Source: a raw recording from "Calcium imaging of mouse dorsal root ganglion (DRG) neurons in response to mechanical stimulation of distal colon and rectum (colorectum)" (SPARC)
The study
The authors record sensory neurons in ganglia still connected to the distal colon and rectum (colorectum), to learn which respond to mechanical and chemical stimulation of the gut and where they lie in thoracolumbar and lumbosacral DRG.

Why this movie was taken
It is one of many recordings across mice, ganglia and stimuli, not chosen for its content and possibly uneventful. It shows the T12 DRG of a male mouse (25.8 weeks, zymosan group), live ex vivo, widefield. VGLUT2 sensory neurons express the calcium sensor GCaMP6f (brighter when calcium rises); only a small share serve the colon. The file name indicates mucosal shear, fluid flow along the colorectal lining; onset times are not recorded. Top: fluorescence as deposited, reduced in size. Bottom: same field, aligned, showing each spot's rise over baseline relative to its surroundings (black none, white 4%), lightly smoothed; it hides whole-field changes, and focus shifts, movement or debris can light it up. Rings or crescents there when tissue shifts are probably dust. 175 frames, 0 to 34.8 s, about 0.2 s apart; one in 12 of 2100 kept, so brief events can be missed. The record's frame rate and pixel size do not fit this file; scale unknown.

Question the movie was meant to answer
Do any neurons in this ganglion change calcium during the recording, and if so, which, when and for how long?

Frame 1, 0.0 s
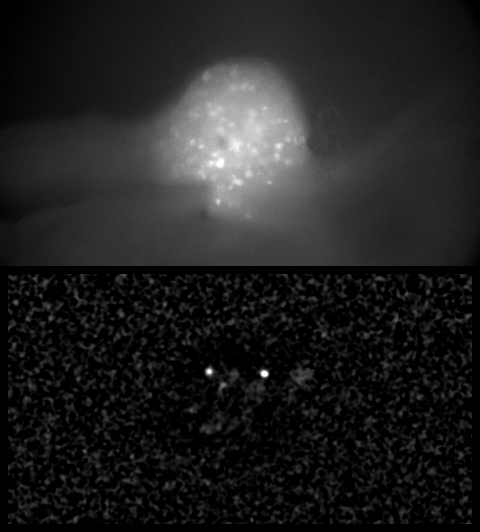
The T12 dorsal root ganglion bulges from the nerve tissue running to either side of it, packed with the cell bodies of sensory neurons. Each neuron has one axon that splits, one branch reaching peripheral tissue and the other the spinal cord. Spikes started at a peripheral ending also invade the cell body, where they open voltage-gated calcium channels; the calcium binds GCaMP6f, which brightens within a fraction of a second and fades more slowly. These cell bodies have essentially no synapses with each other, so each reports mainly its own afferent. Mucosal shear probes which of the few colon-supplying neurons sense flow over the lining, in a mouse from the zymosan group, an irritant used in other work to sensitise colorectal afferents.

Many cell bodies are already bright in the raw fluorescence, but that alone reflects indicator level, resting calcium and depth, not firing. Two compact, soma-sized spots in the middle-to-upper ganglion stand clearly above their own baselines, so two neurons probably have raised calcium as the clip opens. Ongoing discharge, a response already under way or the tail of an earlier one would all fit. The fainter patches, including a diffuse one near the ganglion's edge, are too ill-defined to call neurons; most other cells show no clear rise.

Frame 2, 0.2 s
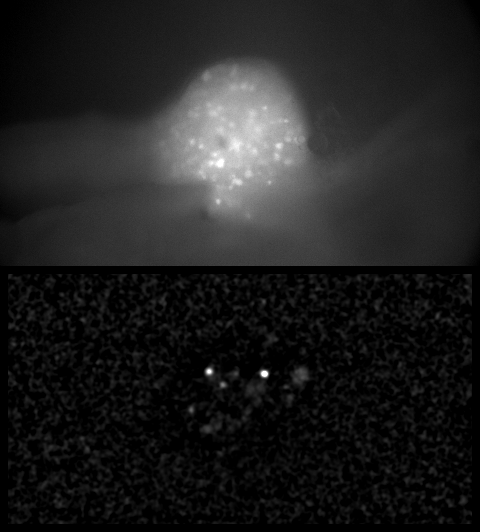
The same two neurons keep their calcium raised, with no visible fall in either over 0.2 s. This persistence makes a chance flicker unlikely, but it does not show that they are still firing. In large, rounded sensory cell bodies, calcium is cleared by pumps and mitochondria, often over a second or more, so a burst that ended before the clip would look much the same. The display also tops out at 4%, so a small decline in the brighter cell would be hidden.

A weaker, compact spot just below one of the two neurons is still there and now looks more soma-like, so it is possibly a third cell with slightly raised calcium. Another faint spot lower in the ganglion is less certain. Both stand out partly because the background noise is lower in this frame, so I would not call either a new response. The broad patch near the ganglion's edge remains too diffuse to assign to a neuron.

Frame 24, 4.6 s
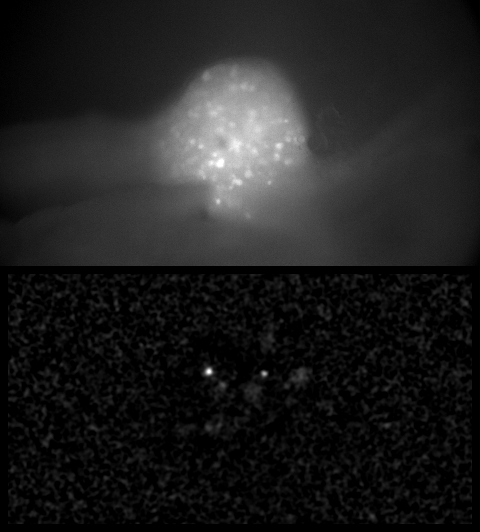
The two neurons now part ways: calcium falls in the one nearer the diffuse marginal patch and stays high in the other. The declining cell, the patch-side neuron, is about 9% brighter than its own low level at first, well above the display ceiling. In the raw fluorescence its fall begins near 1.6 s, about a second before the display shows it. It has lost half by about 3.6 s and keeps only a modest rise by 4.6 s. Its neighbour barely changes and the ganglion hardly shifts, so a focus change or general bleaching is an unlikely cause.

GCaMP6f itself follows a calcium fall in well under a second, so a decline with a half-time near 2 s probably follows the cell body's own calcium, as pumps, and mitochondria after large loads, clear it once firing stops or slows (PMC6709205). The steady cell may still be firing, or may simply clear calcium more slowly; high resting calcium is also possible. Neither can be tied to shear without its onset time.

The possible third cell stays compact in one place and weakens after about 3.4 s, so it is probably a real neuron. The uncertain spot lower in the ganglion fades by about 1.6 s and reappears faintly near 3 s in the same place, so a weakly active cell is possible.

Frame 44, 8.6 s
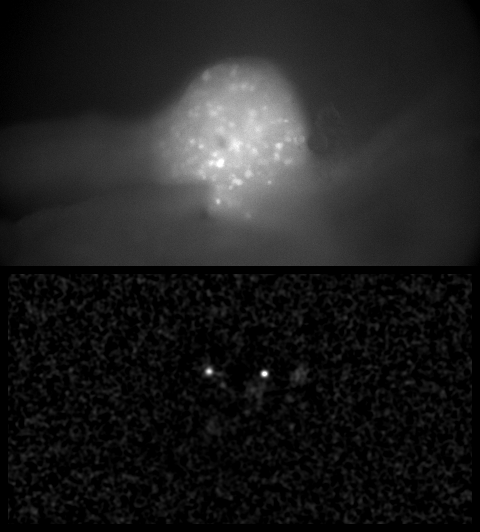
The patch-side neuron starts a second calcium rise, so it was not just recovering from one earlier response. Its calcium falls almost to baseline by 6.0 s, then climbs in two steps, to about 7.2 s and again from 7.8 to 8.2 s with a small dip between. In lumbosacral ganglia, GCaMP6f in cell bodies resolved single spikes up to about 4 per second and fused at 8 (PMC6513768). A stepped climb over two seconds therefore suggests repeated spikes, grouped into at least two spells, adding calcium faster than the cell body clears it. This afferent probably fires in bouts, either spontaneously or as flow over the lining changes; without stimulus times these cannot be separated.

The other neuron stays high until about 6.8 s, dips by roughly a quarter near 7.6 s and partly recovers by 8.6 s, so its firing probably falters and resumes. The dip comes while its neighbour is climbing, which argues against a shared focus change.

A faint, compact spot below the patch-side neuron appears at about 5.4 s and fades after 6.8 s, probably a weak first response in another cell. The possible third cell stays weak. The diffuse patches wax and wane without resolving into cell bodies, so they are more likely out-of-focus tissue.

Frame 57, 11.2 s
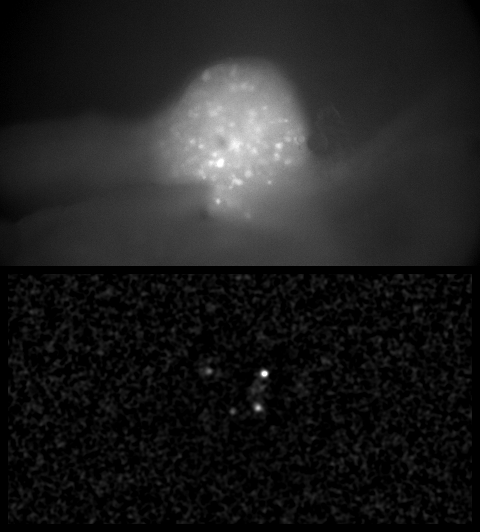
A further neuron joins in as the long-active one winds down. The new cell lies below the patch-side neuron, farther from the ganglion's domed end, at the site of the weak spot seen near 6 s. It shows a faint signal at 9.4 s, loses much of it by 10.0 s, then climbs from 10.4 to 11.2 s into a compact, soma-sized spot. That stepwise climb fits a few early spikes followed by more frequent firing, and the spot's fixed place in a ganglion that hardly shifts makes movement an unlikely cause.

The previously steady neuron loses about half its signal over about 2.5 s, which weakens my earlier suggestion of high resting calcium; its firing has probably slowed or stopped, leaving pumps and mitochondria to clear the calcium. The patch-side neuron looks constant only because of the display ceiling: in the raw fluorescence its second bout builds to a rise near 8% at about 9.6 to 10.4 s and has begun to ease by 11.2 s. Opposite changes within one ganglion favour separate afferents over a shared focus shift, but do not tie any to shear.

A second spot beside the new cell emerges from about 10.8 s and is still faint at 11.2 s; it needs confirmation. The possible third cell is no longer distinct.

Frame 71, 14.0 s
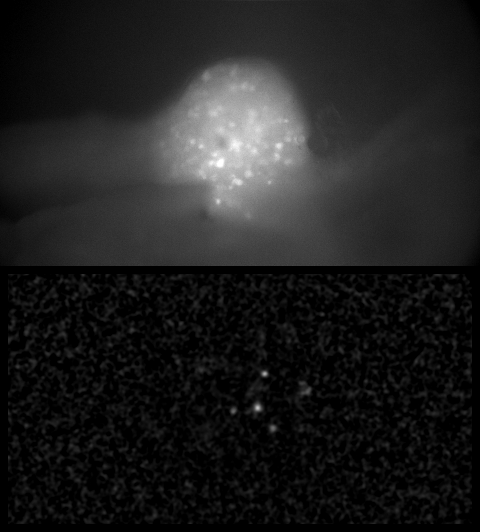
The patch-side neuron comes off its second bout while activity continues in other cells. Behind the display ceiling its raw signal eases near 11.6 s, recovers slightly by 12.4 s, then falls from about 12.8 s with a half-time near 1.3 s, leaving a modest rise by 14.0 s. Both of its declines follow seconds of raised calcium, consistent with bouts of firing separated by pauses in which calcium is cleared. The long-active neuron sinks to near baseline, so its firing has probably stopped or become sparse.

The neuron that joined by 11.2 s peaks near 11.4 s and rises afresh at about 13.0 s and toward 14.0 s after partial dips. Those repeated rises need new calcium entry, so it is probably still firing and not merely clearing slowly. A further neuron probably switches on below it: a compact spot appears at 13.0 s, eases slightly near 13.8 s and grows again by 14.0 s. The faint spot beside the joined cell dims until about 12.0 s and then grows steadily, making a weakly active neuron more likely than noise.

The patch at the ganglion's edge also brightens, but its ragged outline fits out-of-focus tissue or drifting material better than a cell body. The staggered timing does not point to one shared stimulus onset.

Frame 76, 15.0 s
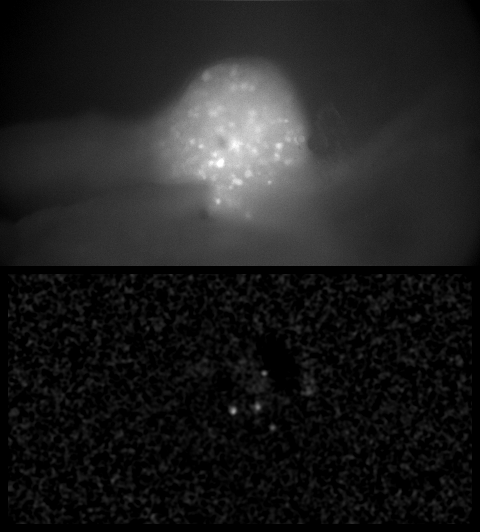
The weakly active neuron beside the joined cell now becomes the most active of the group, which settles that it is a real cell. Its calcium climbs steadily from 14.0 s, gains most of its rise by about 14.6 s and is the strongest in the ganglion by about 14.8 s, probably as its firing speeds up. The joined cell still rises to about 14.2 s and falls only afterwards, so its spikes have probably then thinned out or stopped.

The neuron that switched on below it peaks at about 14.2 to 14.4 s and is already fading. Its short rise and quick fall fit a brief burst, with less calcium to clear than in the cells active for seconds. The patch-side neuron keeps recovering slowly.

A dark oval, much larger than a cell body, opens beside that neuron at 15.0 s. It also darkens the raw fluorescence by a few percent while the ganglion itself does not shift, so it is probably the shadow of something drifting past, not inhibition. It may exaggerate that neuron's last dimming; the other cells changed before it appeared.

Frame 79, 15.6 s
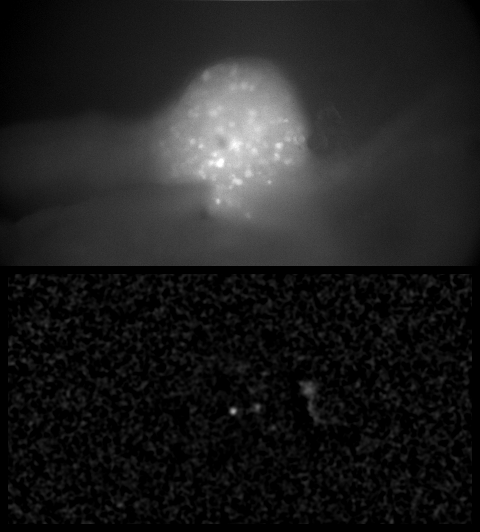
One neuron stays active while the others recover. The cell beside the joined one keeps the strongest soma-sized calcium rise with little change over 0.6 s, so it is probably still firing, although slow clearance could hold calcium up this briefly. The joined cell dims a little further. The short-burst neuron below it falls to about a third of its peak roughly 1.2 s after that peak, as expected if a brief burst left little calcium to pump out.

The patch-side neuron also falls close to baseline. The dark oval moves away from it as it dims, so shadowing is an unlikely cause and its second bout has probably ended; the changing surround may still affect the exact size of the fall.

The oval narrows toward the ganglion's margin, with a ragged bright strip along its outer side. It crosses the tissue within about half a second while the cell bodies stay in place, which fits drifting material, not tissue movement or neuronal calcium. No new neuron clearly switches on.

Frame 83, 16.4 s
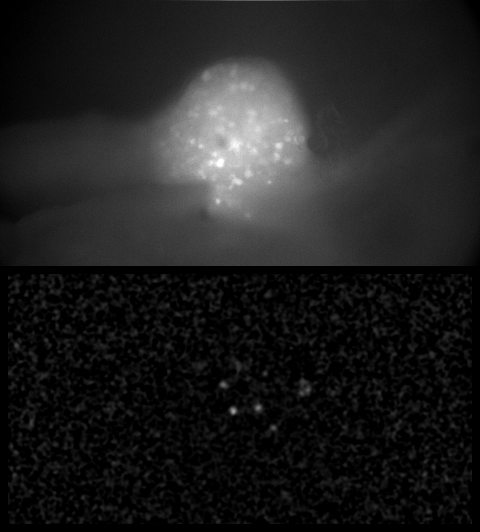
Two neurons that were recovering take up calcium again, and the possible third cell returns, so the activity spreads back out from the single dominant cell. The short-burst neuron reappears by 15.8 s, peaks near 16.0 s and is already easing by 16.4 s. This looks like a second brief burst, so its earlier one was not isolated. The joined cell regains a moderate rise by 16.0 to 16.2 s, probably from a few new spikes.

A compact spot higher in the ganglion emerges at 16.0 to 16.2 s and strengthens by 16.4 s. It occupies the place of the weak third spot seen from the start, not that of either early bright neuron. A return at the same site makes it a real, intermittently active neuron, probably firing again.

The three rises begin within about 0.2 to 0.4 s of each other. Chance, a shared stimulus or some interaction could explain that, and one coincidence cannot decide. A tissue shift is unlikely, because the cell bodies stay in place and the dominant cell barely changes. The bright strip at the margin fades meanwhile. The patch-side neuron stays close to baseline.

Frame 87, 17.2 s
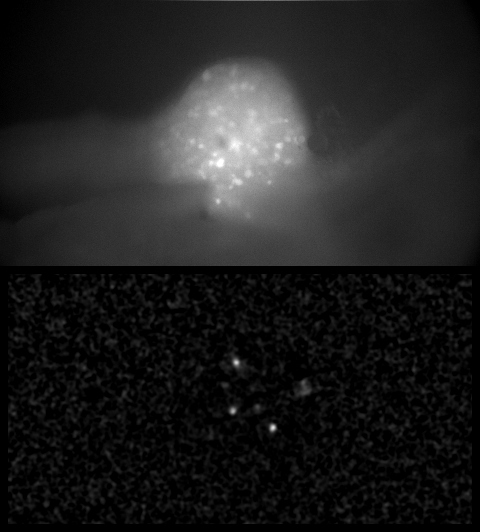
Activity shifts between afferents again: two neurons gain calcium while two others recover. The short-burst neuron, lowest of the active group, reverses its fade. It climbs from about 16.6 s to the strongest rise in the ganglion by 17.0 to 17.2 s, exceeding its rise at 16.4 s. This probably reflects a renewed, denser burst of spikes adding calcium faster than the cell body clears it.

Another neuron, higher in the ganglion, grows from a faint patch at 16.4 s into a compact, strong spot by 17.2 s. It lies between the two early bright neurons and a little nearer the ganglion's domed end, at neither of their sites, so it is a cell with no clear earlier activity here. The third cell peaks near 16.6 s and loses about half its display signal by 17.2 s, and the joined cell also dims, probably as their firing thins out. The dominant cell stays raised with little change.

These opposing trends favour separate firing patterns over a shared focus shift. The patch at the margin stays ragged and still reads as tissue or debris.

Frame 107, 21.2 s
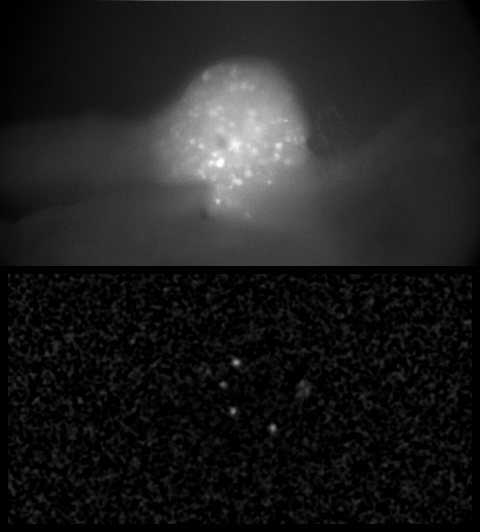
The short-burst neuron fires again, so its activity now looks like repeated, irregular bursts. Its calcium falls from 17.2 s to a modest rise by 18.8 s, climbs to a strong peak near 19.8 to 20.0 s, and eases again by 21.2 s. Its visible peaks lie roughly one to three seconds apart, without a steady rhythm. The calcium never returns to baseline here, probably because new spikes arrive before pumps and mitochondria have cleared the last load.

The higher neuron instead holds its rise to about 19.8 s and then declines gently, which fits sustained firing that slows. The dominant cell keeps a moderate signal, and the joined cell is lost by about 18.4 s, as expected if it fell silent. The third cell, between the higher neuron and the dominant cell, recovers by 18.6 to 19.2 s and is still raised at 21.2 s, so it now fires on through several seconds. The long-active neuron of the opening begins to brighten again in the last 0.2 to 0.4 s.

The cells' different time courses still show no shared onset to link to shear. The marginal patch stays diffuse.

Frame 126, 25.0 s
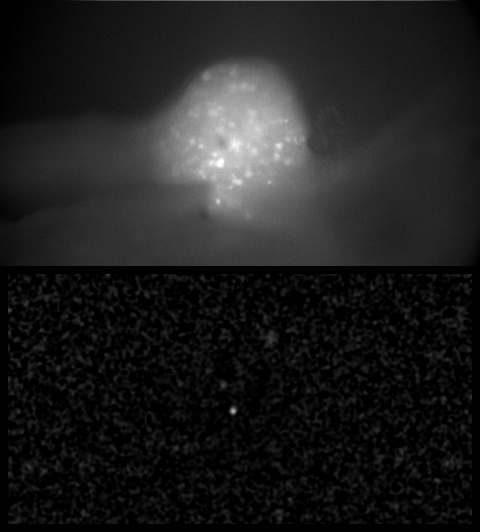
The active group narrows again to one neuron as the others clear their calcium. The short-burst neuron fades from 21.2 s and is lost by about 23.2 s, its first full return to baseline since it began bursting again, so its pause is now long enough for pumps and mitochondria to catch up. The higher neuron declines more gradually, disappearing by about 24 s, as expected when sustained firing stops.

The long-active neuron of the opening, beside the higher one and farther from the marginal patch, has a second bout. It rises from a faint trace to a compact signal by 21.8 to 22.4 s, about half its opening level, then fades to near baseline by 25.0 s. The return at the same site after some six quiet seconds shows that its earlier fall was a pause in activity, not a loss of the cell from focus. The third cell dips, recovers around 23.2 to 24.4 s, and dims again.

The dominant cell dims until about 22.4 s, then climbs to the strongest rise by 25.0 s. Its earlier steadiness therefore hid a firing rate that probably varies. The diffuse patch now high near the ganglion's margin looks like drifting material or tissue movement.

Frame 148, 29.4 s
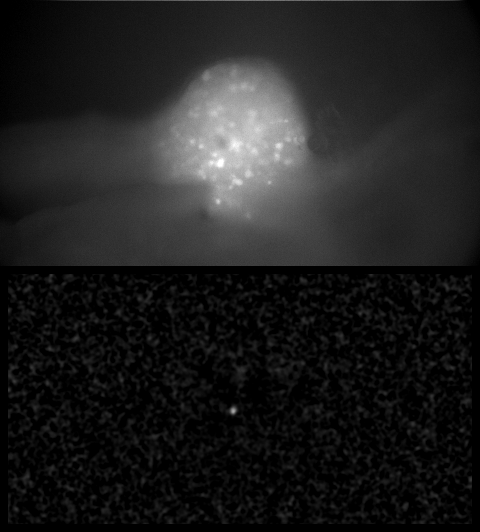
One neuron now carries nearly all the clear calcium signal in the ganglion. The dominant cell keeps a strong, compact rise throughout these 4.4 s with no clear decline. Other cells here lose half their signal in about one to three seconds, so leftover calcium alone is an unlikely explanation. Its afferent is probably still firing, with spikes bringing in calcium about as fast as pumps and mitochondria remove it. Unusually slow clearance in this cell remains possible, and a steady level does not prove an evenly spaced discharge.

The third cell above it sinks by 25.8 s, lingers weakly to about 27.4 s and is then lost, so its firing has probably become sparse and stopped. Higher in the ganglion, a small compact spot appears by 26.2 to 26.4 s, peaks near 26.6 s and fades by about 28 s. Its cell-sized shape, fixed place, quick rise and slower fall make a brief burst in another neuron likely. The shifting patches beside it spread and change shape without resolving into cell bodies, so they are a separate effect. The weak spot low in the ganglion seen at the start glimmers again near 27.6 to 28.2 s, possibly the same cell.

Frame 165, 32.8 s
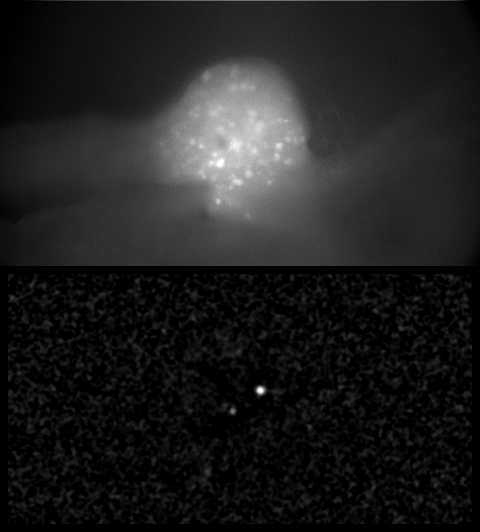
A neuron higher in the ganglion than the dominant cell, toward the marginal side, fires what is probably a dense burst after a quiet stretch. Its calcium is undetectable at 31.6 s, faint at 32.2 s and near the display ceiling by 32.8 s, where the raw rise is about 6%. That is faster than the stepped two-second climb seen between 6 and 8 s. Closely spaced spikes would load the cell body this quickly, before pumps and mitochondria could remove much calcium. Its site matches none of the earlier active cells, and only a diffuse haze was seen there before, so it is a further neuron and not an earlier burster returning.

The dominant cell holds its level to about 30.8 s, dips near 31.3 s, recovers briefly by 31.8 s and then dims to a modest rise, so its long discharge is probably thinning out, although some spikes may continue. The opposite trends in the two compact cell bodies argue against a shared focus shift. A weak, ill-defined spot low in the ganglion at 31.6 and 32.8 s is only a possible neuron. Without the shear onset, the abrupt start could be evoked or spontaneous.

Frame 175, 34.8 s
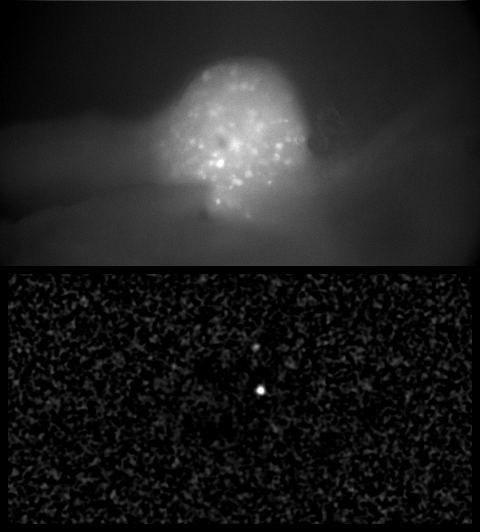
The neuron that switched on at about 32.2 s keeps its calcium high to the end, while the formerly dominant cell is close to recovery. The raw rise of the late cell, which the display ceiling does not limit, stays near 7% from 33.6 to 34.8 s without a decline. Brief bursts seen earlier had begun to fade within that time, so this afferent is probably still firing. The formerly dominant cell fades gradually to a trace by 34.8 s, as expected when a long discharge stops and pumps and mitochondria remove the remaining calcium.

Higher in the ganglion, a compact, soma-sized spot is faint at 34.2 s, clear by 34.4 s and still present at 34.8 s. It sits exactly where a brief rise was seen near 26.6 s, so that event was a real neuron and this is probably its second burst. A weak patch below the active cell grows to 34.4 s and persists, fading, at 34.8 s. It lies at or beside the repeated burster's site, so a weak return of that cell is likely, though its fuzzy outline leaves doubt.

Across the movie, a small set of neurons takes turns at mostly staggered times, probably reflecting largely independent firing. Whether shear drives any of it remains open.

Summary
Sensory neurons in this T12 ganglion report their own afferents: spikes reaching the cell body open calcium channels, GCaMP6f brightens, then pumps and mitochondria clear the calcium. Nine neurons rise above baseline at mostly staggered times while most show no clear change.

Two start with strongly raised calcium and a third weakly. The long-active one stays high until about 8 s, nears baseline by 14 s and has a second, smaller bout at 21–25 s. The one on the side of the marginal patch falls by 6.0 s, rises in steps to a second peak near 10 s and recovers by 15.6 s. The weak third cell fades by 11 s, returns at 16.0 s and lasts to about 27 s. Below them, the joined cell is weakly active near 6 s and clearly so from 10.4 to 18 s. The later-dominant cell starts near 10.8 s, leads by 14.8 s, dips near 22 s, stays strong to about 31 s and is nearly lost by 34.8 s. The lowest neuron bursts repeatedly between 13 and 23 s. A higher neuron is active from 16.4 to 24 s, another bursts briefly near 26.6 s and again from 34.2 s, and a last one switches on near 32.2 s and stays high. The rises probably reflect firing, but no spikes were recorded.

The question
Yes, some neurons change calcium, but the movie answers only partly. Nine compact, soma-sized sites change, for about one second to more than twenty, and a weak tenth is possible. Each keeps its place in the aligned view and also brightens in the raw fluorescence, while the ganglion hardly shifts, so movement or focus cannot explain them. The strongest evidence is the two early neurons (0.0–15 s), the joined cell (10.4–18 s), the repeated burster (13.0–23 s), the higher neuron (16.4–24 s), the dominant cell (10.8–34.8 s) and the late neuron (32.2–34.8 s). Responses begun before the clip or continuing after it have no measurable duration, and frame sampling hides brief events. Without stimulus times, neither shear sensitivity nor colonic origin can be assigned.

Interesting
1. Neurons show different time courses: repeated short bursts in one, a rise lasting over twenty seconds in another. Decay half-times run from about 1 to 3 s. This could mean different afferent classes or different calcium clearance. I am confident of the contrast, not its cause. Simultaneous electrical recording, or clearance after fixed spike trains, would separate these.

2. Some rises coincide: at about 16.0 s three nearby cells brighten within 0.2–0.4 s. Two of them, the joined cell and the burster, fluctuate together no more clearly than chance allows (correlation 0.3 over 8 s). Independent firing is simplest, but in mice with colonic inflammation coupling between satellite glia increases, and neuron–neuron coupling rose from 0.7% to 12.1% (PMC4602093). Coupling, or a shared stimulus, is a low-confidence guess. Full-rate recordings could test for above-chance coincidence, before and after gap-junction block and in untreated mice.

3. In another recording of this same field, probably during graded distension, mostly different cells brighten; of these nine sites only the repeated burster's becomes strongly active. In lumbosacral ganglia, afferents responding to both flow and distension were classed as muscular-mucosal (PMC6513768). That identity is a guess here, because spontaneous bursting would look the same. Repeated, timed shear and distension with no-flow controls would decide.

